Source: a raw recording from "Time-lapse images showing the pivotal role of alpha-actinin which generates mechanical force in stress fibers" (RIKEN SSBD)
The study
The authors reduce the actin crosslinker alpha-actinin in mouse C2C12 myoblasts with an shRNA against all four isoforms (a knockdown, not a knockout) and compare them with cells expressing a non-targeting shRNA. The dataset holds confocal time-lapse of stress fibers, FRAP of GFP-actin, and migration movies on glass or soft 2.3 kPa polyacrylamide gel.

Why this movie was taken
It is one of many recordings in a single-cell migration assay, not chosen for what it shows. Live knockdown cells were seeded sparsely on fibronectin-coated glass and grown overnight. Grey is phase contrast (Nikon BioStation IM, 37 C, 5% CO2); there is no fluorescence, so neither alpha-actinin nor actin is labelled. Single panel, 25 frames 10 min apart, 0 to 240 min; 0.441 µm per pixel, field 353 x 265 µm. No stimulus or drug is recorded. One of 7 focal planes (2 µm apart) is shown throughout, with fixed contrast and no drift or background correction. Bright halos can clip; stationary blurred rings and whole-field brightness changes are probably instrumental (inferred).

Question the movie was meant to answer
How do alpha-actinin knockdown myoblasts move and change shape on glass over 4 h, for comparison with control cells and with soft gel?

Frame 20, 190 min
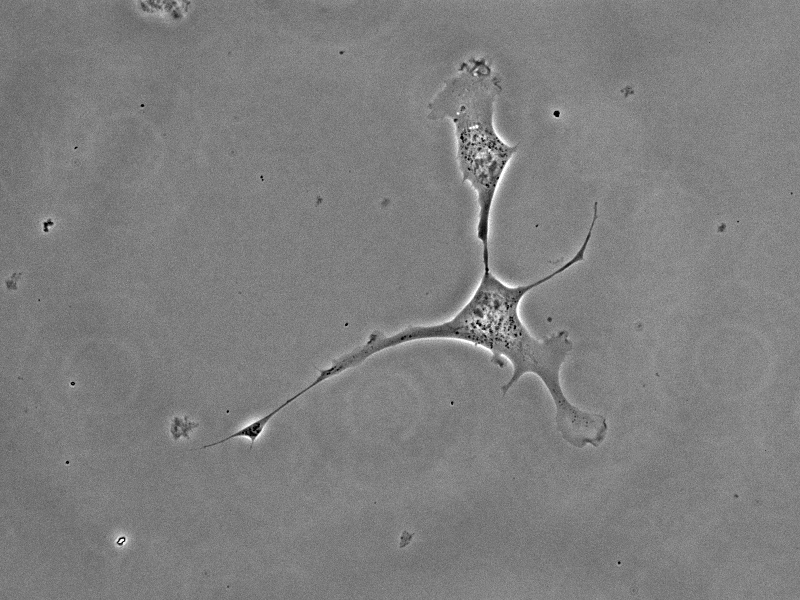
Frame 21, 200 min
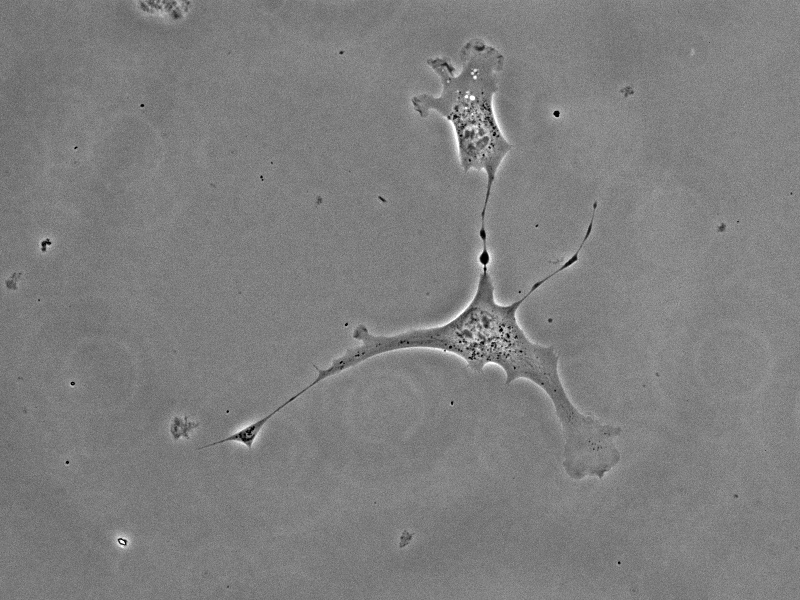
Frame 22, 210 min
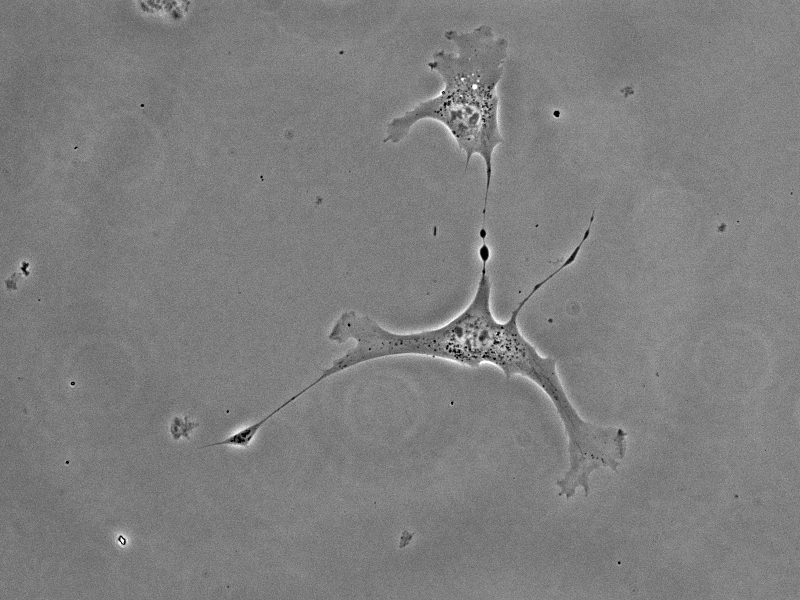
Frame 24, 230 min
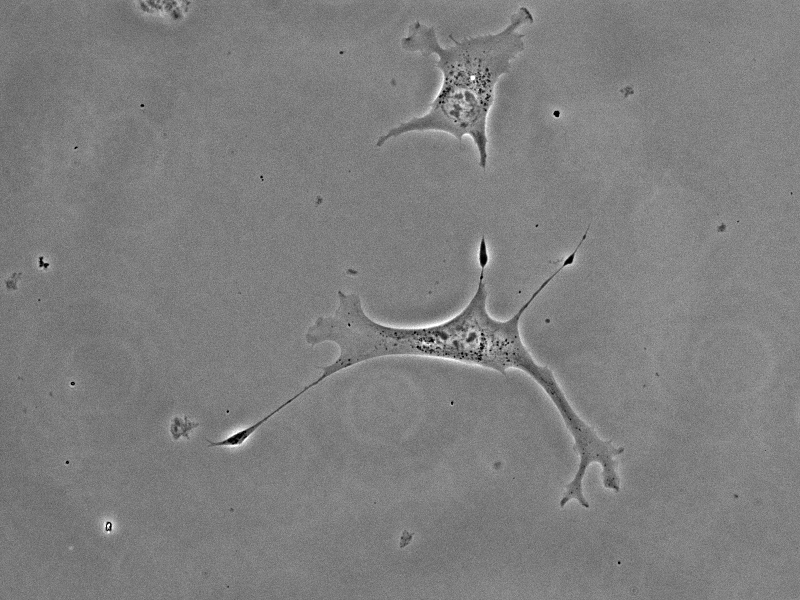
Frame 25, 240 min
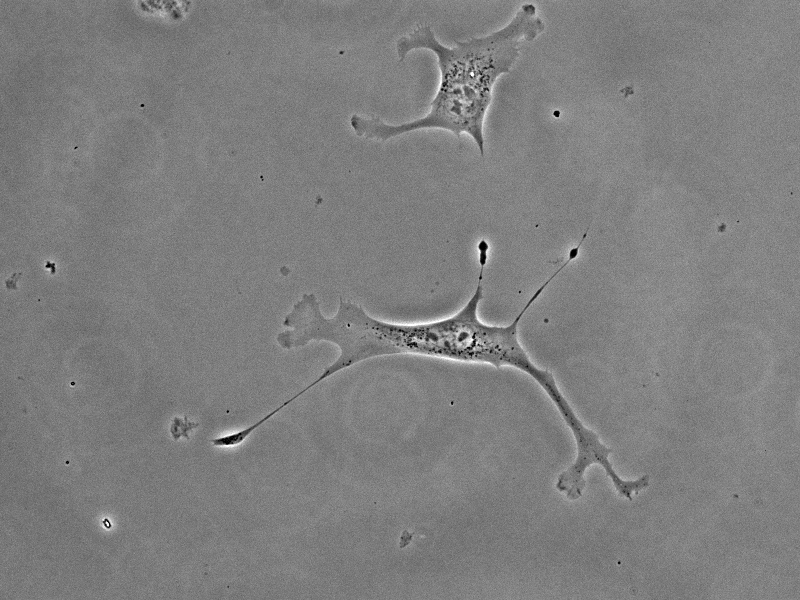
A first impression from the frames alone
The daughters come apart by rupture of the drained tail, not visibly at the putative midbody. Frames: the upper daughter's rear drains to a beaded strand (200 min). The strand thins to a thread (220 min) and no thread is resolved at 230 min. The break lies on the upper daughter's side of the beads, while the small dot stays on the sister's tip. Inference: if the dot is the midbody, separation left upper-daughter cytoplasm outside the sister or passed it to her, and canonical abscission was not the step that parted the cells. Migration-driven bridge rupture is known in re-adhering fibroblasts, so the mode has precedent; the rupture site and the transferred cytoplasm are the less ordinary part.

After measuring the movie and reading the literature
Dividing muscle cells separate by a snapped tail
In the one completed separation seen, two daughters of a mouse myoblast visibly parted where one daughter's thin trailing tail disappeared, about 17 micrometres or more from the likely midbody, leaving beads of tail hanging on the other daughter.

What cannot be tested comes first: nothing here is labelled, so midbody identity, ESCRT action, membrane sealing and the cause of the break are inference. The claim rests on one event: 1 of 1 completed separations and 1 of 2 divisions in six movies.

A C2C12 myoblast with reduced alpha-actinin has a metaphase-like plate at 140 min and is furrowed at 150 min. At 180 min the waist lies near y=269 px; at 190 min the darkest point of the strand is there, and from 200 min it is a small dot. That makes it a reasonable midbody candidate. The upper daughter crawls away and its rear drains into a strand beaded on its own side of the dot.

The upper thread is clear at 200-220 min (z -25, -27, -12) and undetected at 230-240 min. A path search allowing slant agrees, although at 220 min it clears its null only narrowly, and the lower stretch of thread was near noise already then. The break could therefore have begun slightly earlier, or a thinner tether could remain. By 230 min the gap is about 32 um wide and begins some 17 um above the dot. The large beads merge and stay linked to the dot.

So the visible parting away from the dot is confirmed, and the interpretation is partly supported. The cells might already have been sealed at the dot, with only a tail fragment snapping. Transfer of cytoplasm is not shown: bead darkness falls 7% and area 9% by 240 min, the beads stay outside, and clipped pixels prevent a stricter test.

The tail's behaviour looks ordinary. In another knockdown movie, a strand with no division nearby pearls and breaks; controls have beaded retraction strands. The second division, also knockdown, has a small dot on a thinning thread nearer the lower daughter, but no large beads and no completed separation. No control division was seen, so no role for alpha-actinin can be claimed.

The file shows a single fixed plane out of seven. That could hide a thread but could not create the beads, retracted tips or gap.

The nearest paper opened, PMC5823655, reports traction rupture of bridges in re-adhering fibroblasts; PMC7142149 shows mouse fibroblasts dividing without ESCRT-III, and the review PMC9730121 proposes migration-driven rupture. What remains is the site of one break. The probable source paper could not be opened, and the strand-pearling literature was not searched. Imaging a midbody marker, CHMP4B and membrane every 10-30 s, with bead photobleaching, would decide.

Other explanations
1. Abscission had already sealed the bridge at the dot while a tether held; only a tail fragment then snapped. About 20-25%, not excluded. Against: weakly, the bead-dot link persists, but a sealed link would look the same.
2. The dot is not the midbody (ordinary bead, or the midbody lies in a large bead). About 20-25%, overlapping others. Against: position at the furrow and later constancy. Even if the bead at y=258 were the midbody, the final gap lies above both large beads.
3. A thread below detection persists after 230 min. About 10-15%. Against: both path searches null and the ends round up; but the lower thread was near noise already at 220 min.
4. Alpha-actinin-specific effect: untestable, 0 control divisions seen. The authors' review reports lower traction after depletion, which does not favour it.
5. Cytoplasm passed into the sister: not shown. The beads remain outside at 240 min; a small leak is not excluded because of clipping.
6. Focus, drift or excerpt artefact. About 3%: this file shows one fixed plane throughout, chosen from 7. That selection could hide an out-of-plane thread (rival 3), but cannot create the beads, retracted tips or gap. There is no projection or averaging in the file; my profiles average rows.

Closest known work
Nearest: PMC5823655 (passages opened). Same: daughters on fibronectin pull apart until the bridge ruptures without ESCRT. Differs: re-adhering, previously suspended cells whose midbody had dissolved; no distant break with beads kept on the sister in the passages read.
PMC7142149 (passages opened). Same: adherent mouse fibroblasts can complete division without ESCRT-III recruitment (8/25 wild type without CHMP4B). Differs: no drained-tail break in the passages read.
PMC9730121 (passages opened), review: suggests mechanical rupture when cells migrate far apart, citing Burton & Taylor 1997 (not opened).
PMC6174351, PMC7994562 (abstracts only): one daughter inherits the midbody after a one-sided cut.
Left as new: only the position of the visible break, in one event. Strand pearling and rupture literature was not searched (limit reached), so even that may be known.

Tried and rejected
Straight and slanted/bowed thread searches after 230 min: null, with positives at 210 min (strong) and 220 min (marginal). Threshold gap length: uninformative (73 rows at 220 and 230 min). Bulk bead absorption by the sister: not seen, but clipping limits this. Replicates: one other division, unfinished at movie end. Controls: no division in the frames viewed, so no comparison. Automated drift check failed and was not rerun. The last literature search was refused.

